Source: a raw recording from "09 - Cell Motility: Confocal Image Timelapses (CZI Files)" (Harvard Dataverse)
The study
Live cells carrying a constitutive red reporter were imaged hourly in hydrogels (3D culture inferred) in four sessions. There are three conditions, Control, Stiff and CondMed, inferred from names to mean untreated, gel stiffening and conditioned medium, each with three gels and three fields per gel. Species, cell type and gel composition are not stated.

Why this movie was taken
It is one of many recordings collected for tracking cell motility, here Control, gel 3, field 3; it was not chosen for what it shows. Left (grey): red reporter, maximum projection of 27 confocal planes (nominal step 5.67 µm), so depth is lost. Right: the same signal in red over brightfield (grey, middle plane only), used by the authors to track gel drift. Both panels show one 639 µm field, 1.07 µm/pixel, 10x/0.30. Ten frames, 1 h apart, are labelled hours 15-24; what hour 0 marks is unknown. Fluorescence is lightly smoothed and its brightest parts saturate; contrast is fixed through the movie. Drift is uncorrected: whole-field motion is gel or stage drift, and cells may brighten or fade by changing depth. Brightfield objects without red may lie outside the imaged depth. Large round outlines are unidentified.

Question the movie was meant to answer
Do cells in the control gel move or change shape over these 9 h, apart from shared drift, and if so how?

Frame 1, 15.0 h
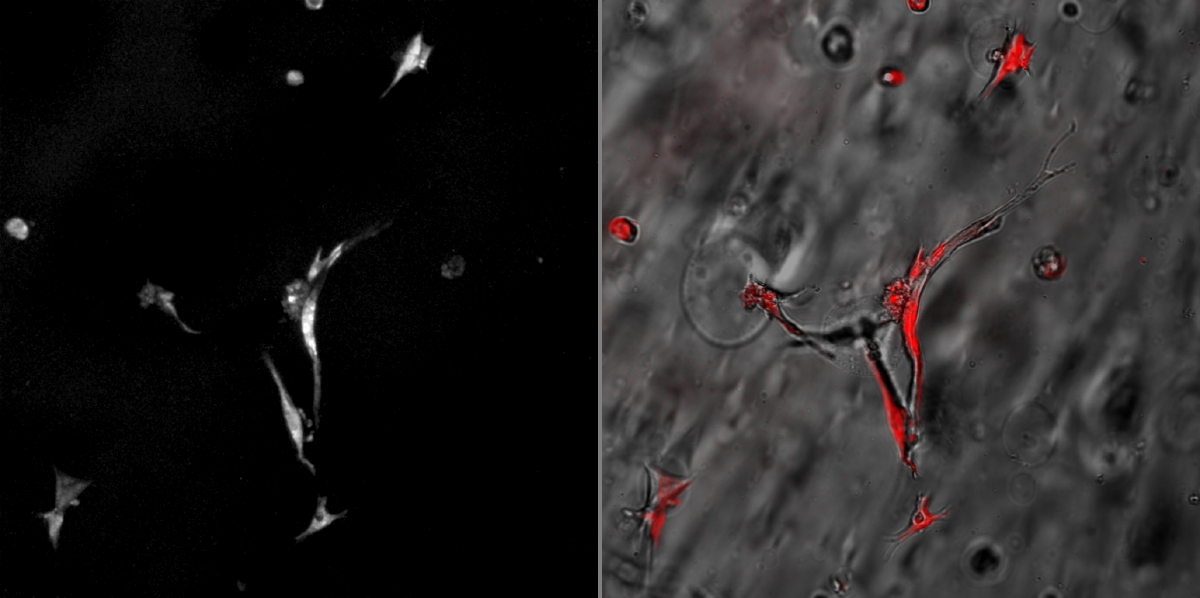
These cells live inside a hydrogel, where a migrating cell normally has to push out actin-driven protrusions, grip the matrix, pull with actomyosin, and squeeze through or degrade the mesh. The constitutive reporter shows the cell bodies, not any signalling activity, and the experiment asks how far the cells move and reshape in untreated gel.

By 15 h the population is already mixed. Several cells have spread into spindle or stellate, mesenchymal-like forms, so the gel evidently allows adhesion and protrusion. In the central group, a curved strand at least 250 µm long, probably more than one cell end to end, runs beside a tapered spindle cell, and their lower ends converge. Brightfield follows the strand's upper process past the detectable reporter to a forked tip. It also shows an arm linking the group toward a granular cell on its left, and a second process of that cell reaching back about 30 µm. The arm carries little red, so it may be unlabelled or dim cells, or remodelled matrix. A triangular cell and a short tapered cell touch near the lower left edge.

Other cells remain round, about 20 µm across, and have either not spread or have retracted. The lumpy, granular bodies beside the strand and on the left cell could be blebbing, dying or clustered cells. One frame cannot show which cells are moving.

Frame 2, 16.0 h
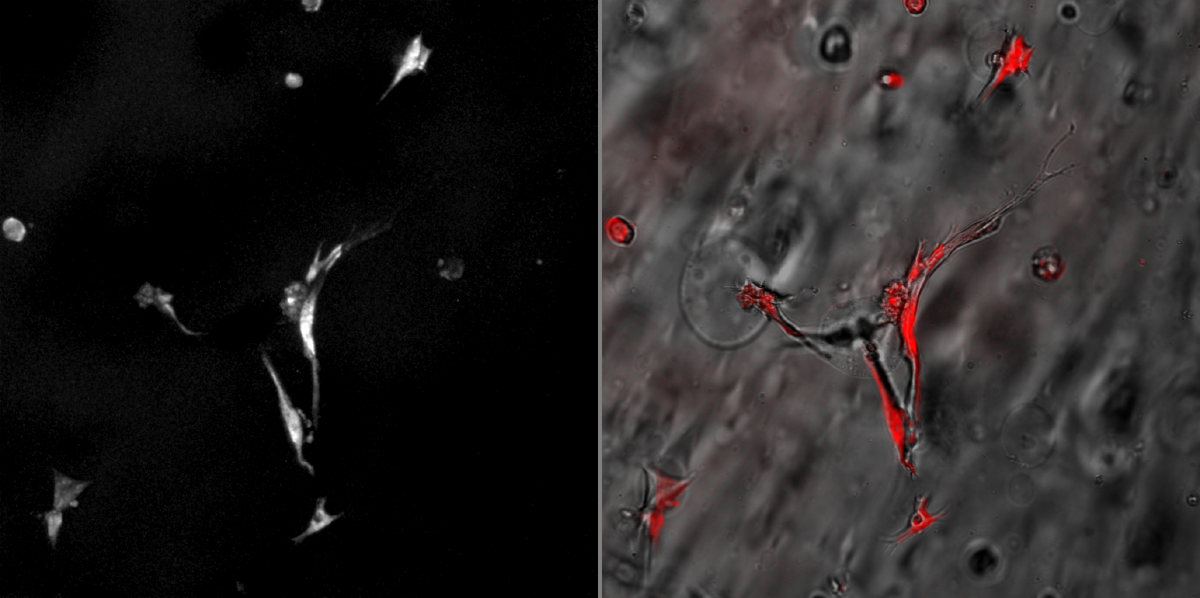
The left cell pulls back one of its processes this hour while every cell body holds its position. At 15 h a thin brightfield process ran from its granular body toward the central group; its tip is now about 15-20 µm closer to the body and the thin sheet beneath it has shrunk. Actomyosin has probably drawn in a weakly gripped extension. The same cell puts out fine spikes on the side away from its tail, where only a short spike stood before, so it withdraws on one flank while probing on another.

The strand also probes: a side process near its upper bend is about 7 µm longer in reporter and brightfield, and the side prong of its distal fork reaches several micrometres farther. None of these changes carries a cell body forward, and the displacement of a micrometre or two shared by all cells is gel or stage drift. In other 3D matrices, mesh size is a major limit on moving the cell body and nucleus even when protrusions form (PMC6158345).

The lumpy bodies persist without obvious fragmentation, which makes rapid apoptotic breakup less likely but does not exclude blebbing. A faint sheet spans the arms at the central junction in both frames, perhaps the thin lamella of a cell carrying little reporter.

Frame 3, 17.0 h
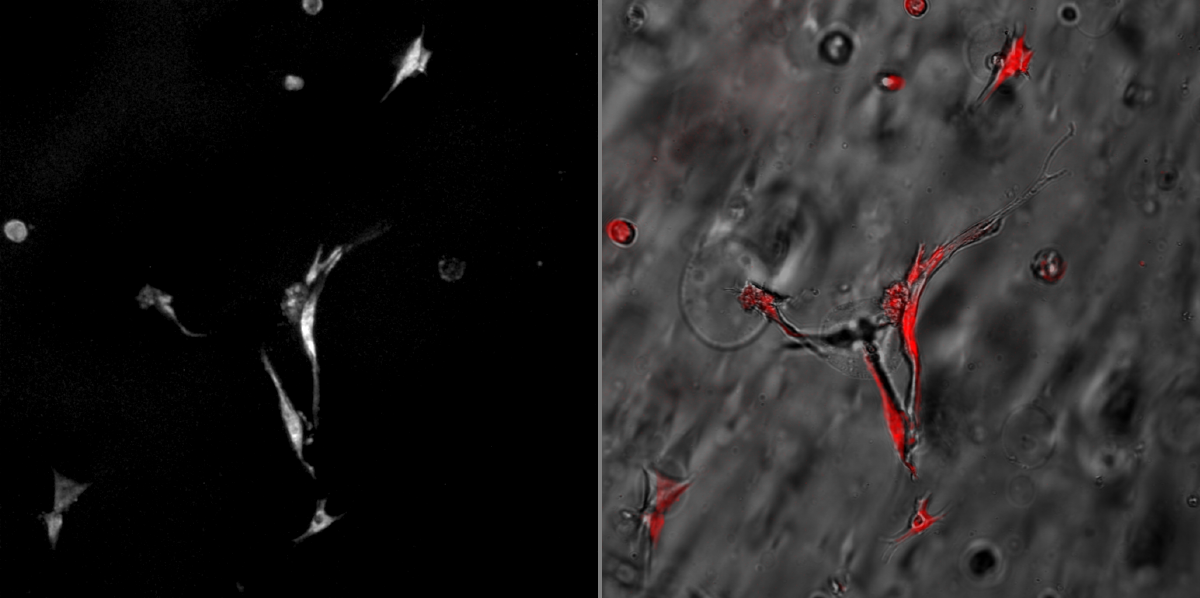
The cells stay anchored for another hour, but one loses a bud. A rounded, reporter-filled bud about 10 µm across projected from the edge of the triangular cell near the lower left at 15 and 16 h; now only a small bright spot remains there, and the bud has gone from brightfield too. The cell may have drawn it back, as a long-lived bleb or blunt protrusion, or shed it. At the same time the broad cell near the top has a thin filament about 13 µm long at its tip, probably an actin-based probe.

At the far end of the strand's upper process, one prong of the fork is about 15 µm shorter in brightfield, while the other prong and the shaft stay equally sharp. A general focus shift is therefore a poor explanation, and local retraction is more likely, although the tip alone could have tilted out of the plane.

The left cell's curved tail keeps its length and bend and its fine spikes persist, so they have not led to an advance of the body. The lumpy bodies remain intact, further weakening the case for rapid apoptotic breakup.

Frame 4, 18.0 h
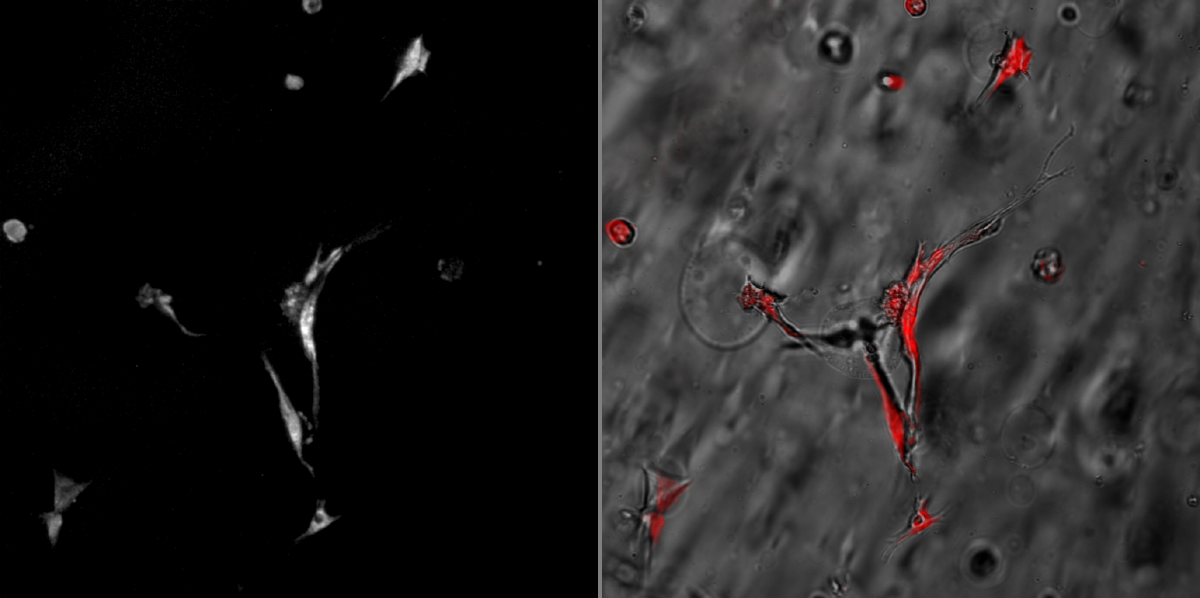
The cells spend another hour anchored, exchanging some fine processes for others without travelling. The left cell has withdrawn the fine spikes it held at 16 and 17 h on the side away from its tail, and its side process is now a blunt corner, while the curved tail stays put. The broad cell near the top has lost the thin filament it showed at 17 h. Probes that disappear within an hour or two probably failed to build lasting adhesions.

At the strand's distal fork, the prong that shortened at 17 h reaches out again by about 10 µm and carries fine spikes. Since the neighbouring prong stays sharp throughout, repeated extension and withdrawal is more likely than a general focus change.

Beside the broad cell, a small round body lies about 5 µm closer to it than before and its interior looks rearranged; it may be a bleb drawing in or a loosely attached cell shifting. The strand's bright body again narrows abruptly into its lower process, so the smoother taper at 17 h was not lasting.

The lumpy bodies keep their size while their knobby edges change subtly. Surface blebbing remains possible, but hourly frames cannot follow individual blebs, which in other cells usually last only minutes.

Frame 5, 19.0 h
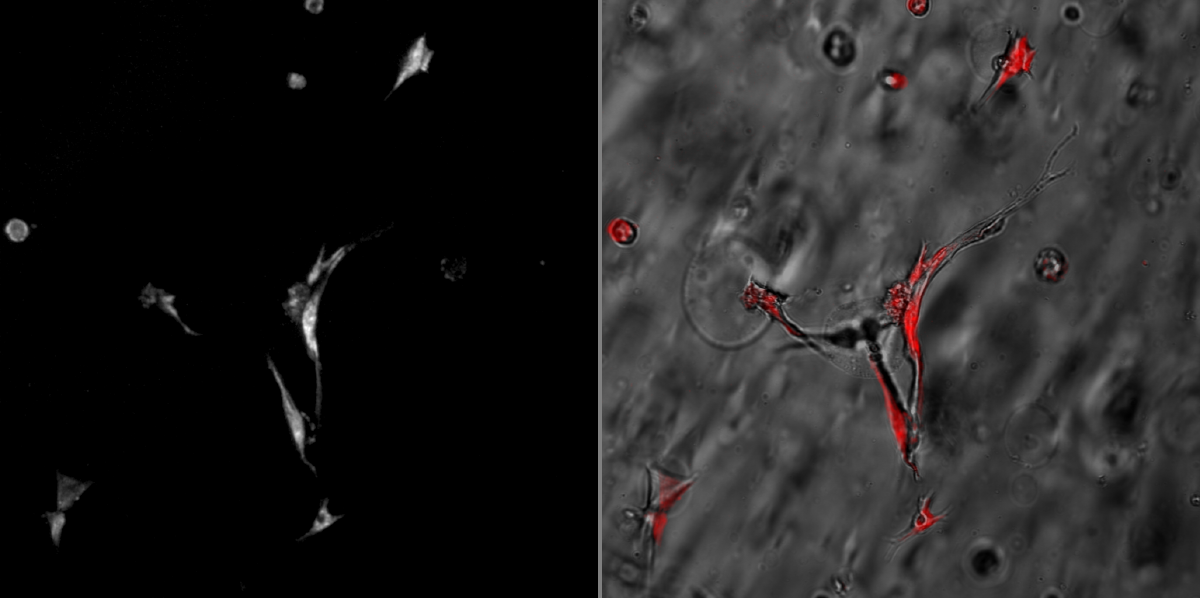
The cells remain anchored for a fourth hour, and the clearest candidate for reshaping is the left cell's trailing process. Its reporter-filled tail loses the slight hook at its end and looks roughly 5 µm shorter and straighter once shared drift is allowed for. The granular body does not move, and the brightfield arm beyond the tail still reaches the central junction. The cell may be drawing cytoplasm out of the tail tip, or straightening it under actomyosin tension, while thin attachments persist. All the cells have dimmed together since 16 h, most to about 70-80% of their signal at 15 h, so faint tips are harder to see and so slight a change needs confirmation.

The strand keeps its full body and abrupt lower taper. At its distal fork the main prong holds, but the dark part of the side prong is several micrometres shorter, leaving a thin spike. The shaft is stable while this one branch keeps changing length.

The lumpy bodies persist, and the round cells show no spreading. The right-hand round cell fades most, but because every cell fades together this is mainly a change in imaging, perhaps with some depth change of its own.

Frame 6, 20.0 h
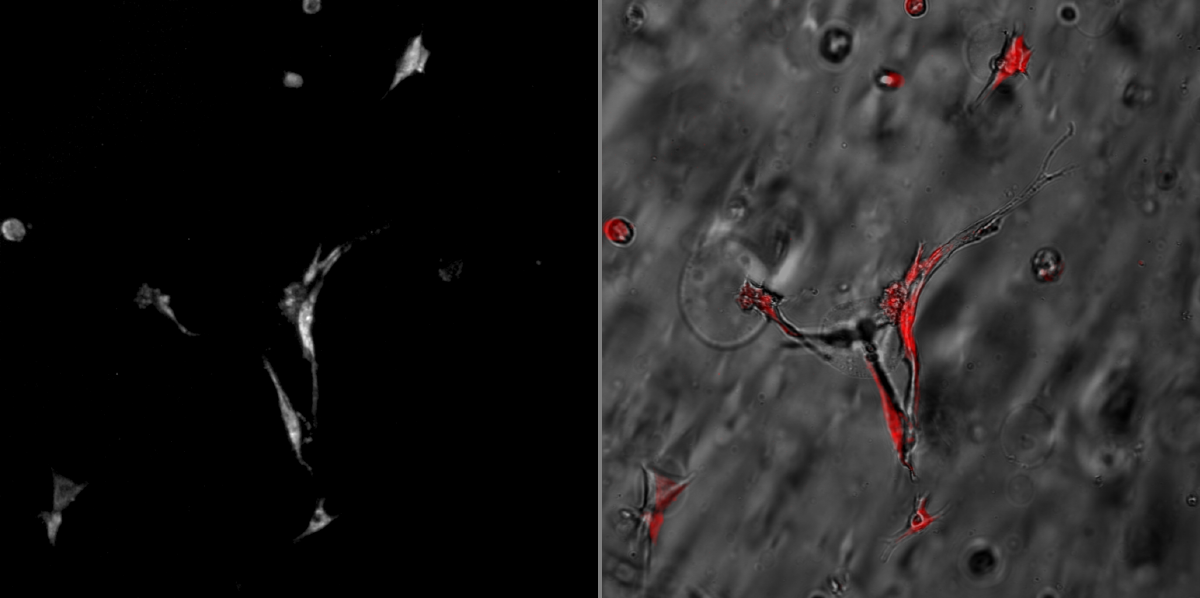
The strand pushes its side prong out again while the cell bodies stay anchored for a fifth hour. The distal prong gains about 15 µm in brightfield, regaining the reach it had at 16 h, while the main prong and the shaft hold still. A protrusion that extends, withdraws and returns along the same line probably follows a gap or softened track in the gel without gaining enough grip to pull the cell along it.

The one change that looked like the start of rear retraction has not continued. The left cell's reporter-filled tail is no shorter than at 19 h and its tip appears slightly hooked again, so the earlier shortening was probably a transient flexing, a small tilt or measurement scatter. The granular body keeps its place relative to its brightfield arm and the large round outline beside it.

The strand retains its side process, full body and abrupt lower taper, and the adjacent spindle cell keeps its length. In an actively contractile cell, such constancy would suggest that adhesions and matrix resistance balance actomyosin pull; these frames measure neither force nor adhesion. The lumpy bodies stay intact, and the round cells still show no spreading. Most displacement remains shared drift.

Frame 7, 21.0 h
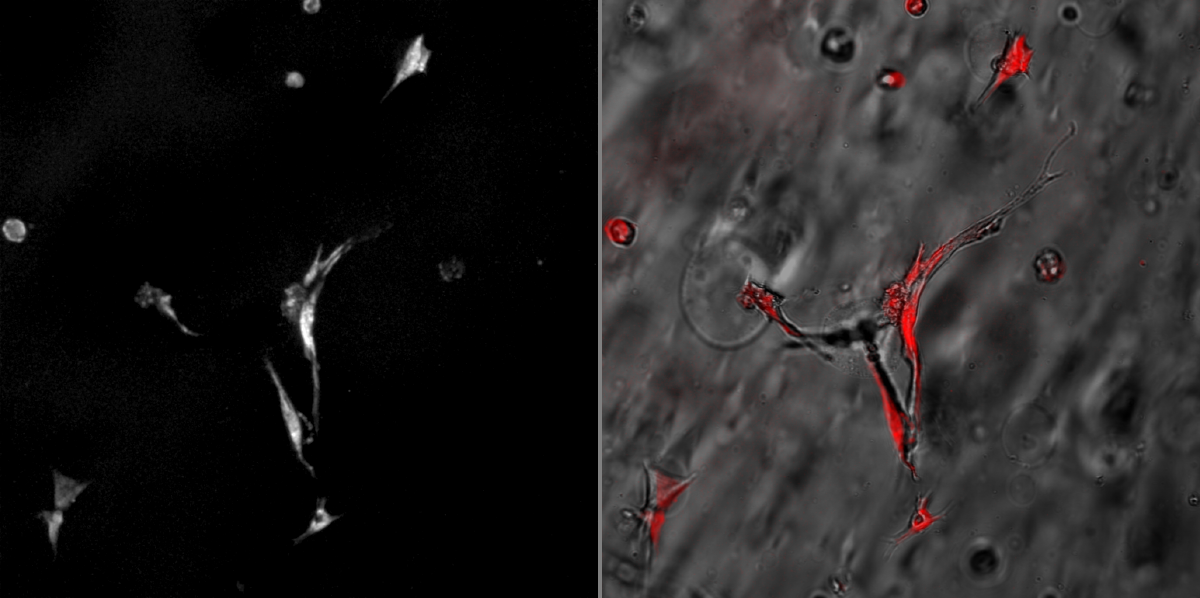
The strand withdraws the prong it had just extended, and the cell bodies stay anchored for a sixth hour. The side prong of the distal fork is about 15 µm shorter in brightfield, while the main prong and the fork's base keep their place and sharpness. This out-and-back change, now seen twice around a steady shaft, favours repeated probing over a general focus shift.

Near the lower left edge, the tapered cell below the triangular one shows a thin tail reaching about 10 µm farther than at 15-16 h, when the reporter was similarly bright. It may be extending a process, though a tilt could bring a thin tail into view.

The left cell keeps its granular body and slightly hooked tail at the same length, which confirms that the tail shortening at 19 h did not begin a rear retraction. All the cells brighten by roughly a third or more and the diffuse haze present at 15-17 h returns. So general a change points to imaging conditions, not new reporter synthesis or a depth change in single cells. The left round cell keeps the bright rim and darker interior it has shown for the last two hours, perhaps reporter excluded from a vacuole or nucleus, and has not spread.

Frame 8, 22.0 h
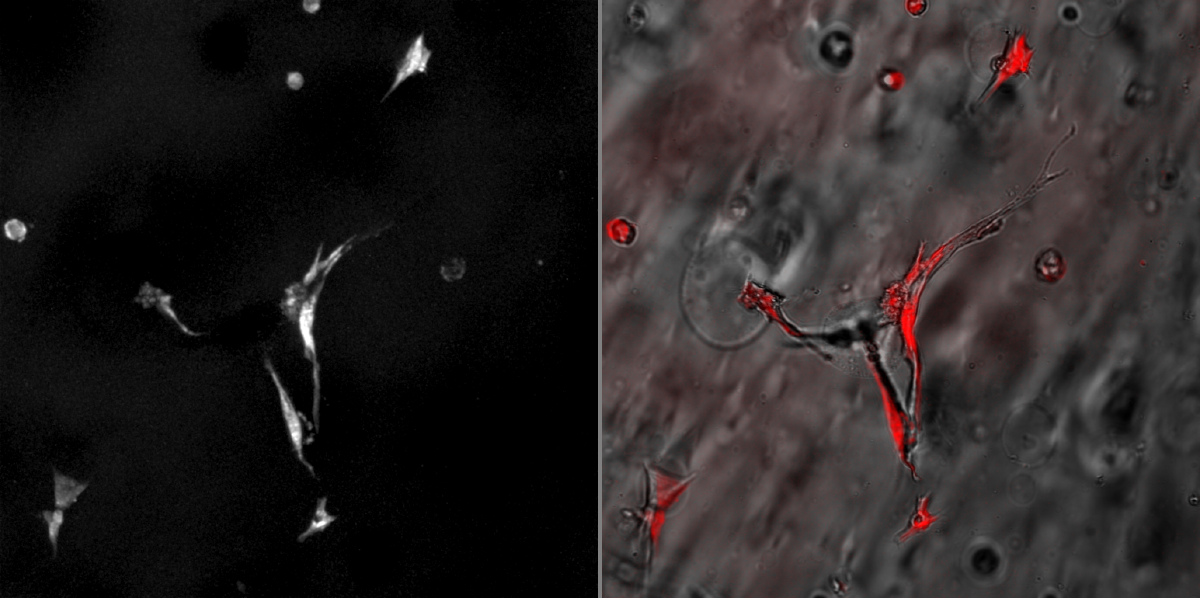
The small stellate cell below the strand draws in its side arms, the clearest reshaping so far in an otherwise anchored population. In brightfield its lower-left arm had held two long prongs, reaching well beyond the detectable reporter, since 15 h. The steeper prong has now shortened by about 15-20 µm and both end in a blunt stub, while the long right-hand spike has lost roughly 10 µm. The reporter at the right tip draws back by a similar amount. The body and the upper arm stay where they were and remain in focus, so this is a real change of shape without travel. Probably the tips lost their grip and actomyosin pulled them in, returning cytoplasm to the body and the upper arm, which looks thicker. The cells and background are brighter, which should make faint tips easier to see, so dimming cannot explain the loss.

The left cell's tail shows no net growth beyond what brightening reveals. The reporter-poor arm beyond it now stands out as a dark gap in the haze, so it displaces or shades whatever carries the haze and adds little reporter of its own. The strand, its spindle neighbour and the lumpy bodies hold their places. The right-hand round cell shows a ring-like rim but has not spread.

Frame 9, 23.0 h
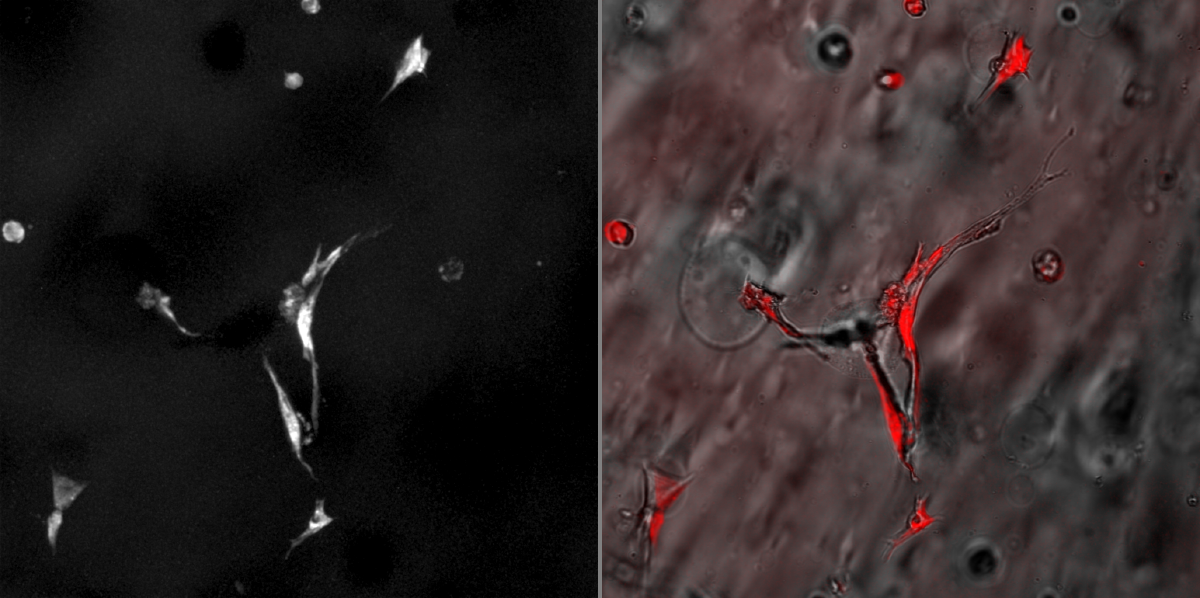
The small stellate cell beneath the strand pushes out its lower-left arm again, the fastest local reshaping in this otherwise anchored population. After allowing for the shared drift, the reporter-filled tip lies about 20 µm farther out than at 22 h and ends in a thin taper. Brightfield shows prongs back along the steep line occupied until 21 h, so this is regrowth, not a faint tip made visible by the haze. The withdrawal at 22 h was therefore temporary for this arm. Its right-hand arm remains short. Actin polymerisation probably drives the new reach, perhaps along a track already opened in the gel, with fresh adhesions needed before the cell could pull itself along; so far the body has not followed.

Near the lower left edge, the tapered cell below the triangular one loses the side lobe, about 10-15 µm wide, that it had carried since 15 h, leaving a smooth spindle with a few faint specks beside it. All the cells are brighter than an hour ago, so the lobe has not simply dimmed; the cell has probably pulled it in, or it has moved out of the imaged depth.

The left cell's tail, the strand and its spindle neighbour show no clear net movement. The lumpy bodies remain intact and the round cells unspread.

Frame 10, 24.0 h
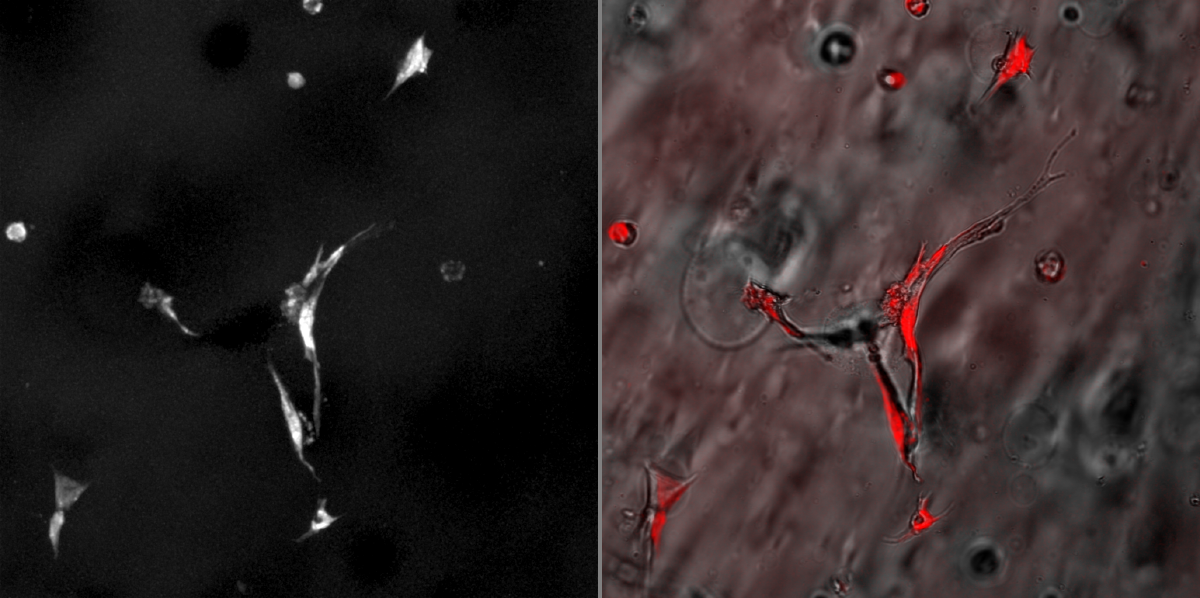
The small stellate cell beneath the strand exchanges one branch for another and reshapes again without travelling. After shared drift is allowed for, the reporter-filled lower-left tip lies about 20 µm back from its 23 h position. Brightfield shows why: the steep prong has gone, and a single branch now extends at a shallow angle to about the place where the arm's other prong lay until 21 h. On the opposite side the right-hand spike regrows by about 15-20 µm to its earlier reach. The cell has probably lost its grip at the steep tip and retracted it by actomyosin contraction while actin drives extension on the other branches. The 23 h extension therefore did not become a stable leading process, and any body shift is no more than a micrometre or two. A small round bulge now sits at the base of the lower-left arm, perhaps a bleb.

The left cell, strand and spindle keep their relative positions, the lumpy bodies stay intact and the round cells unspread. Near the lower left edge, the lobe lost at 23 h has not returned. Over these 9 h, the cells in this control field remain in place while their processes extend and withdraw; hourly projections could miss brief or depth-directed movement.

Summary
In 3D gels, mesenchymal cells generally advance by extending actin-rich processes, gripping the matrix, pulling the body forward and releasing the rear. From 15 to 24 h, the cells here show parts of that cycle at most: processes extend and withdraw, but bodies do not follow. The spread cells keep their elongated or stellate forms. The left cell withdraws a side process by about 15-20 µm between 15 and 16 h. The long strand keeps its shaft and main fork prong while the side prong repeatedly lengthens and shortens by 10-15 µm. Near the lower left edge, a triangular cell loses a 10 µm bud by 17 h and its tapered neighbour loses a side lobe by 23 h.

The small stellate cell below the strand changes most. It holds two lower-left prongs and a long right-hand spike until 21 h, withdraws them by roughly 10-20 µm at 22 h, regrows the steeper prong at 23 h, then loses it at 24 h as a shallower branch and the right-hand spike extend to their earlier reach. Strong anchorage or confining mesh could explain why probing does not become travel.

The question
The movie answers this partly. Cell bodies show no clear lateral migration: once shared drift of about 3 µm is removed, the strand, spindle, left cell, stellate cell and lower-left pair stay within about 3 µm of their starting places over 9 h. Some cells do change shape, best shown by the small stellate cell at 21, 22, 23 and 24 h, whose arms alter by roughly 10-20 µm around a stationary body, in both reporter and brightfield. The left cell's apparent tail shortening at 19 h is small and did not develop. All cells dim to about 70% of their 15 h signal near 20 h and then brighten, with background haze following the same course, so faint tips cannot be compared by brightness alone. Two other control fields share this time course, which points to imaging. Projection hides movement in depth, and hourly sampling misses brief excursions. One field cannot represent the control condition.

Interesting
1. The stellate cell and the strand's side prong both regrow along lines they used before. They could be following tracks already opened in the gel, or old attachments left behind. I am confident of the reshaping, less so of its cause. Imaging F-actin, adhesions and the matrix every few minutes in 3D, with mild myosin or protease inhibition, would test whether contraction withdraws the arms and whether tracks guide their return.

2. A reporter-poor arm persists between the left cell and the central group, and stands out as a dark gap in the haze from 22 h, so it displaces or shades the haze. It could be unlabelled cells, a thick out-of-focus process or compacted matrix carrying tension between cells. The structure is clear; its identity is uncertain. Membrane and nuclear stains plus matrix imaging would identify it, and laser cutting with bead tracking would test tension.

3. Lumpy bodies beside the strand and on the left cell stay intact for 9 h, and round cells stay unspread. They could be viable but poorly adherent, persistently blebbing, or already dead. Persistence is well supported; viability is unknown. Viability and caspase dyes with faster imaging would separate these, and added adhesion ligand would test whether round cells can spread.

